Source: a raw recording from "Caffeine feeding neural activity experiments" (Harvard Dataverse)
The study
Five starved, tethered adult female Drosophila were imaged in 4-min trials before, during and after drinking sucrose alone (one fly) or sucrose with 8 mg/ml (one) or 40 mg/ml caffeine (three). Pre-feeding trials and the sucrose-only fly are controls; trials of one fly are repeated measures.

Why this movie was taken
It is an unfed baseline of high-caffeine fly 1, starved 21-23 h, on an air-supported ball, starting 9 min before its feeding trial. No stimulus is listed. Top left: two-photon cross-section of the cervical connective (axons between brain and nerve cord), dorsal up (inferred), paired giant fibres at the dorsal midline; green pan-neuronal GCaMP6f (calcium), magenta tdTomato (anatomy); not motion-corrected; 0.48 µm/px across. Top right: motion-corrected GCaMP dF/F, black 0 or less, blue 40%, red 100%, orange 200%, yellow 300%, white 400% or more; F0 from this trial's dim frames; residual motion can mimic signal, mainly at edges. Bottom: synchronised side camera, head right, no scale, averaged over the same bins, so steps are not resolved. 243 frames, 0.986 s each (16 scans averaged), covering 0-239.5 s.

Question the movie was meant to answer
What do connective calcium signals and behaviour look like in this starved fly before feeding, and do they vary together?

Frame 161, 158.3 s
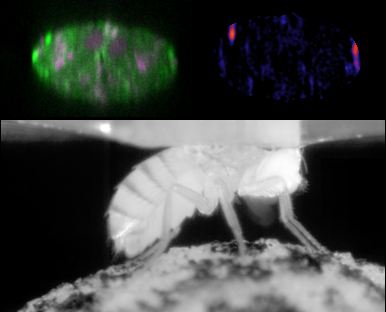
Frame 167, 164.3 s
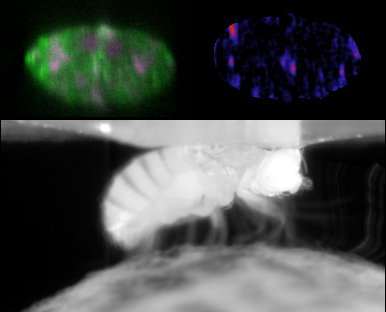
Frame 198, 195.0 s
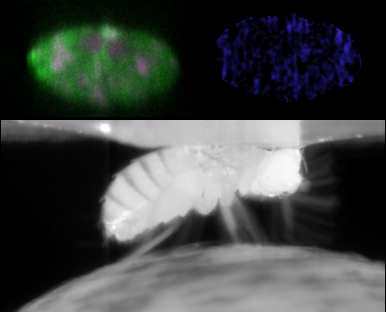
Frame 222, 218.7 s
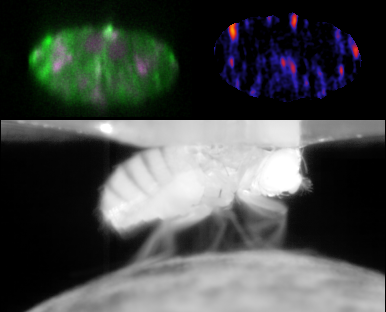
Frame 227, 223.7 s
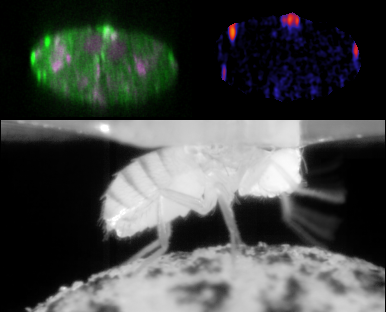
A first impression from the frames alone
The largest paired-bundle burst comes during a stand, after it has already lasted about two seconds. Seen: after two still seconds with the proboscis out, the pair jumps to about 400% at 189.0 s and is still near 270% at 190.0 s, with a steady ball and the proboscis retracted; it is fading at 191.0 s when the proboscis is out again. Decay from a walking burst cannot explain it, and the quiet tissue makes motion unlikely. Established elsewhere: some descending axons beside the giant fibres encode resting. Inference: proboscis retraction, swallowing, a resting decision or an action hidden from the side camera could drive it. Other stands and extensions left the pair dark, so it is not a plain rest signal.

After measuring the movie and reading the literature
Rare paired nerve-fibre bursts, not tied to proboscis
In a standing, unfed fly, nerve fibres on both sides of the neck's dorsal midline flared together within one second and then faded; similar rare flares appear in four of five other recordings, and one clear mouthpart withdrawal in four was followed by a flare.

A starved fly that has just stopped walking extends its proboscis for about two seconds and withdraws it. In that bin a few axons beside the dorsal midline of its neck connective light up. What drives them, which cells they are and whether a hidden movement occurred could not be tested.

The burst itself is real. The left member goes from 25% to 335% and the right from 1% to 165%, then they fade over about 1.5 s. Raw green rises more than threefold while the anatomical channel changes by 1.01-1.13 fold. The image resolves three profiles. The 400% peak is a display cap, F0 comes from dim frames and inflates the percentage, and raw green is clipped in 43 pixels. One-second averaging cannot create the threefold rise, but it hides onset order: 'together' means within about one second. Averaging also blurs leg movements.

Proboscis retraction is a poor explanation. Of four clean retractions in stands, one is followed by a burst. Three other bursts may have followed extensions but leg blur prevents a verdict.

In this trial 8 of 11 bursts of the left member are in still bins, more than shifted controls give; the right member alone shows no bias. After caffeine this fly has 3 of 3. Against a general rule, many long stands are dark, and the numbers are 4 of 8 in fly 3 and 1 of 3 in the fed sucrose trial. The central neighbour is higher in motion, so the dorsal bundle holds units with different behaviour.

A missing test was run after the first draft: the flanking members were measured separately, with the central unit and tissue mean removed. They co-vary in 5 of 5 movies tested, weakly in the caffeine trial, and both exceed 40% in 10 of 14 events outside the main movie. Four of five other movies have at least one such event; the unfed sucrose trial does not show it. In fly 3 dorsolateral spots on both sides rise in 8 of 8 events. In fly 1 only the left-edge spot is supported (8 of 11), and in the sucrose fly lateral partners are not. ROIs and events came from the same movies, and red also rises at some events elsewhere, so this needs held-out trials.

Passages read in the source describe connective-wide caffeine waves, not these bursts. Aymanns et al. 2022 already place rest-encoding descending axons near the giant fibres and laterally. What may be new is brief, rare co-firing that follows neither rest nor proboscis consistently. This is probably a new case of sparse, state-related connective axons.

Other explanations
1. Proboscis retraction (about 0.07). For: it retracts exactly between 191 and 192. Against: of four clean retractions in stands only 1 is followed by a burst; the other three read L 0-1%. Bursts at 17, 172 and 205 have no clear prior extension, 44 comes during one. Not decided: 179, 226 and 242 have high proboscis-box values before them (79, 111, 89), possibly leg blur; moving-bin peaks 12, 122 and 139 cannot be scored. Swallowing is not visible.
2. Rest or halt coding (about 0.2). For: 8 of 11, and 3 of 3 after caffeine, in fly 1. Against: many long stands dark, brief not sustained, R unbiased, no bias in fly 3 (4 of 8) or the sucrose fly (1 of 3).
3. Hidden act: far leg, wing, gut or ovipositor (about 0.3). Not testable here.
4. Motion or edge artefact: about 0.03 for frame 192. Higher for some events elsewhere, where red also rises (ratios to 1.45), though green rises more.
5. Walking-burst tail: under 0.02, dark beforehand.
The rest of the probability is an internally timed or other unidentified drive.

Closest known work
Nearest: PMC9605690 (Aymanns 2022, opened, passages). Same: connective imaging in behaving flies; a very small fraction of descending neurons encode resting, lying medially near the giant fibres and at the lateral extremities. Differs: regression on rest; here events are brief, absent from many stands, and in fly 3 as frequent in motion. Left as new: rare co-firing of dorsal-midline members, with dorsolateral partners clear in fly 3.
PMC10076225 (Chen 2023, opened, passages): rest ascending neurons, and proboscis-extension ascending neurons that ramp over trains; no ramp or regular extension response here.
PMC11446846 (Sapkal 2024, opened, passages): identified halt neurons; no comparable connective bursts in the passages read.
PMC9411199 (source, opened, passages): connective-wide waves after high caffeine; these bursts are local and occur unfed.
PMC13657632 and PMC1933254: search results only, not opened; no inference drawn.

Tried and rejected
Retraction trigger: 1 of 4. Motion at frame 192: red 1.01-1.13 fold, green 3.3-fold or more. Walking tail. Right-edge partner in fly 1: partial r 0.24, null maximum 0.28. Lateral partners in the sucrose fly: weak or none. General stand rule: fails outside fly 1. General pair claim: both members exceed 40% in 10 of 11 main events and 10 of 14 others. Visible-case control: the same ROI method picks up central unit C, which is higher in motion.
Limits: events and ROIs were picked from the same movies, including lateral spots from burst-triggered maps, so correlations are partly circular and need held-out trials. The two trials of a fly are repeated measures. Thresholds were chosen after looking; p values are uncorrected. Red rises at some events elsewhere (1.35 and 1.22 in other2, 1.45 in other4, 1.37 in other6, 1.25 in other8; 1.21 at main frame 226).

